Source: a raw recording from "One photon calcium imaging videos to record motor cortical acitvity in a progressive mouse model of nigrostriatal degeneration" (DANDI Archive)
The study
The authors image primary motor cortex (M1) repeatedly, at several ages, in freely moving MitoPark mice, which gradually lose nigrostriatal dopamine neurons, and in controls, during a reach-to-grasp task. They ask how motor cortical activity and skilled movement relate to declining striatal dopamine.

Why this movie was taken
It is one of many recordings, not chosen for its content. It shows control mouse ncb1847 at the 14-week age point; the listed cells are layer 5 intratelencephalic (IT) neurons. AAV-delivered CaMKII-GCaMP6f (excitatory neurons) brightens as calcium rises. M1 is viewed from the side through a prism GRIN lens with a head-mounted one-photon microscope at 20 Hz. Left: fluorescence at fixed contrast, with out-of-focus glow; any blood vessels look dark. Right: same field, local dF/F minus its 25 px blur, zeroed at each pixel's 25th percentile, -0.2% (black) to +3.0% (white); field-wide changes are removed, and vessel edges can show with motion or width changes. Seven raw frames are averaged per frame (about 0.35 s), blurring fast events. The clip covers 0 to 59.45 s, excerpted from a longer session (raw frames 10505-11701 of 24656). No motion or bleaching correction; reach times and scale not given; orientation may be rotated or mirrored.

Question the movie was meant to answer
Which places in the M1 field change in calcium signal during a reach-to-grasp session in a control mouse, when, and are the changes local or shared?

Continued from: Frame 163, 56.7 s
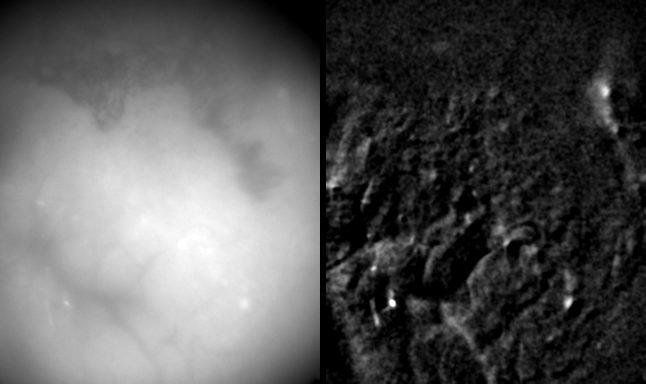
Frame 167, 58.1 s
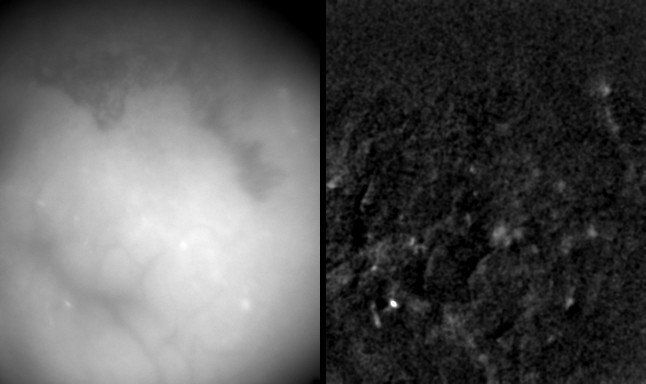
One neuron keeps firing through another displacement, and little else proves lasting once the brain settles. The cell beside the large vessel remains clearly raised both while the tissue holds its shifted position, until 57.4 s, and as it returns by 58.1 s, though it loses about a quarter of its peak rise. Continuing but slower spiking would maintain its calcium. The adjacent short streak also persists, again favouring a calcium-filled process. The thin line rising from the cell fades as the cell dims. It was clear earlier, at 55.6 s, when the tissue was nearly steady, so it is probably a process of the same cell rather than displacement alone.

The outer group's compact spot dims sharply in the same return, so its reappearance at 56.3 s was probably mostly movement rather than renewed firing. The field-wide brightening also ends with the return, falling from over 2% to baseline. Beside the central cell, a hazy pair becomes clearer at 57.7 s and remains, though one member was already visible during the shift; deeper cells or neuropil calcium could explain it. A weak source on the flank beyond the centre is apparent at 58.1 s, perhaps a new bout. The far-edge patch lingers faintly, so return may be incomplete.

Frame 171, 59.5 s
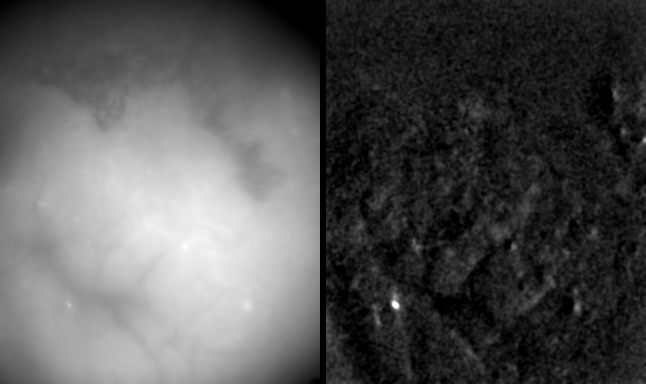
The same neuron beside the large vessel keeps its calcium high to the end, while briefer activity around it dies away. Its signal recovers between 58.4 and 59.1 s, with the tissue nearly steady, so it is probably still spiking. As the tissue settles by 58.4 to 58.8 s, the far-edge patch and most outlines vanish. The flank source stays visible to 58.8 s and weakens by 59.1 s, consistent with a short bout. One member of the hazy pair also fades first, so its sources probably differ. The neighbouring short streak dims gradually, while a small forked source persists, perhaps a cell with a process.

The short line above the vessel-side cell is still there at 58.8 to 59.1 s, recovering slightly as the cell does, which supports a dendrite of that cell, though scattered light from the cell could mimic it. A broad haze high in the field appears then, possibly neuropil calcium.

At 59.5 s the brain shifts again: bright cells move together, and the far-edge patch's site turns dark, suggesting a different direction. New bright spots there are not evidence of firing.

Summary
Layer 5 IT neurons carry M1 output to other cortical areas and to the striatum of both hemispheres (PMC6120881). Their spiking admits calcium, which brightens GCaMP6f until the ion is cleared. Here a few neurons were active at a time, and the set kept changing. The central cell led at 0 s and faded after 4.9 s. An edge cell rose at 8 s, peaked near 9.5 s and drained until about 16.8 s. A neighbour of the central cell fired at 16.8 s, 19.6 s and, most strongly, near 25.9 s. Activity thinned around 24 s and 36 to 40 s, then recovered, with several neurons active together by 46.2 s. A cell beside a large vessel, probably briefly active at 43.0 s, rose again from 49.0 s and was the strongest source from about 52 s to the end. Many bouts lasted a second or two, while others tapered over several seconds. The brain shifted repeatedly, for example at 12.2 to 13.3 s, 35.0 to 35.7 s and 47.6 to 51.8 s, outlining vessels and making a largely false far-edge source. Raw fluorescence over the whole field also rose and fell by up to about 4%, often with these shifts.

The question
The movie answers this partly: changes were both local and shared. Local changes are clearest in the central row (0.0, 16.8 and 25.9 s), the edge cells (8 to 15 s and 36.4 s), the outer group (44.4 to 49.0 s) and the vessel-side cell (43.0 and 49.0 to 59.5 s). Most onsets were staggered, though three sources stepped up together near 8.0 s. The map removes field-wide changes, but the raw view shows them, nearly identical everywhere: about 3% at 12.6 s, 2% at 20.6 to 22.4 s with the tissue almost still, 4% at 51.1 s, and a rise at 53.2 s before the tissue moved. More local sources tended to be active when the field was brighter (r about 0.55), also in near-still frames. A shared calcium component is therefore likely but not proven; blood volume, focus, scattered light or light delivery could contribute. The sudden map-wide outlines at 12.2, 49.0 and 59.5 s were tissue movement. Without reach times, no bout can be tied to reaching, and one control clip cannot address dopamine.

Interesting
1. The vessel-side cell stayed active for about 10 s, dipping near 53.2 and 58.1 s and recovering each time. Slow calcium clearance alone would not recover, so repeated spiking is likely. It could encode a maintained posture or state, or fire tonically; I am fairly sure of the course, not of its meaning. Motion-corrected traces aligned to video, or electrophysiology, could test it.

2. Field-wide brightness tracked both tissue shifts and the number of active cells. In other work movement-related activity spreads across dorsal cortex (PMC8324299), so neuropil calcium during movement is a plausible cause. The link with active cells recurs in this mouse at 16 weeks but not in another control, so I am unsure how general it is. A calcium-insensitive fluorophore and accelerometry could test it.

3. Close neighbours sometimes seemed to alternate, as at 17.5 to 20.3 s and 39.2 to 42.3 s, and some rises began near shifts (16.8, 31.5, 36.4 and 54.2 s). Across the clip, however, near pairs were no more anticorrelated than distant ones, and local onsets did not reliably follow shift speed. Independent timing and coincidence are enough to explain both here. A full session with known movements would be a stronger test than one minute.

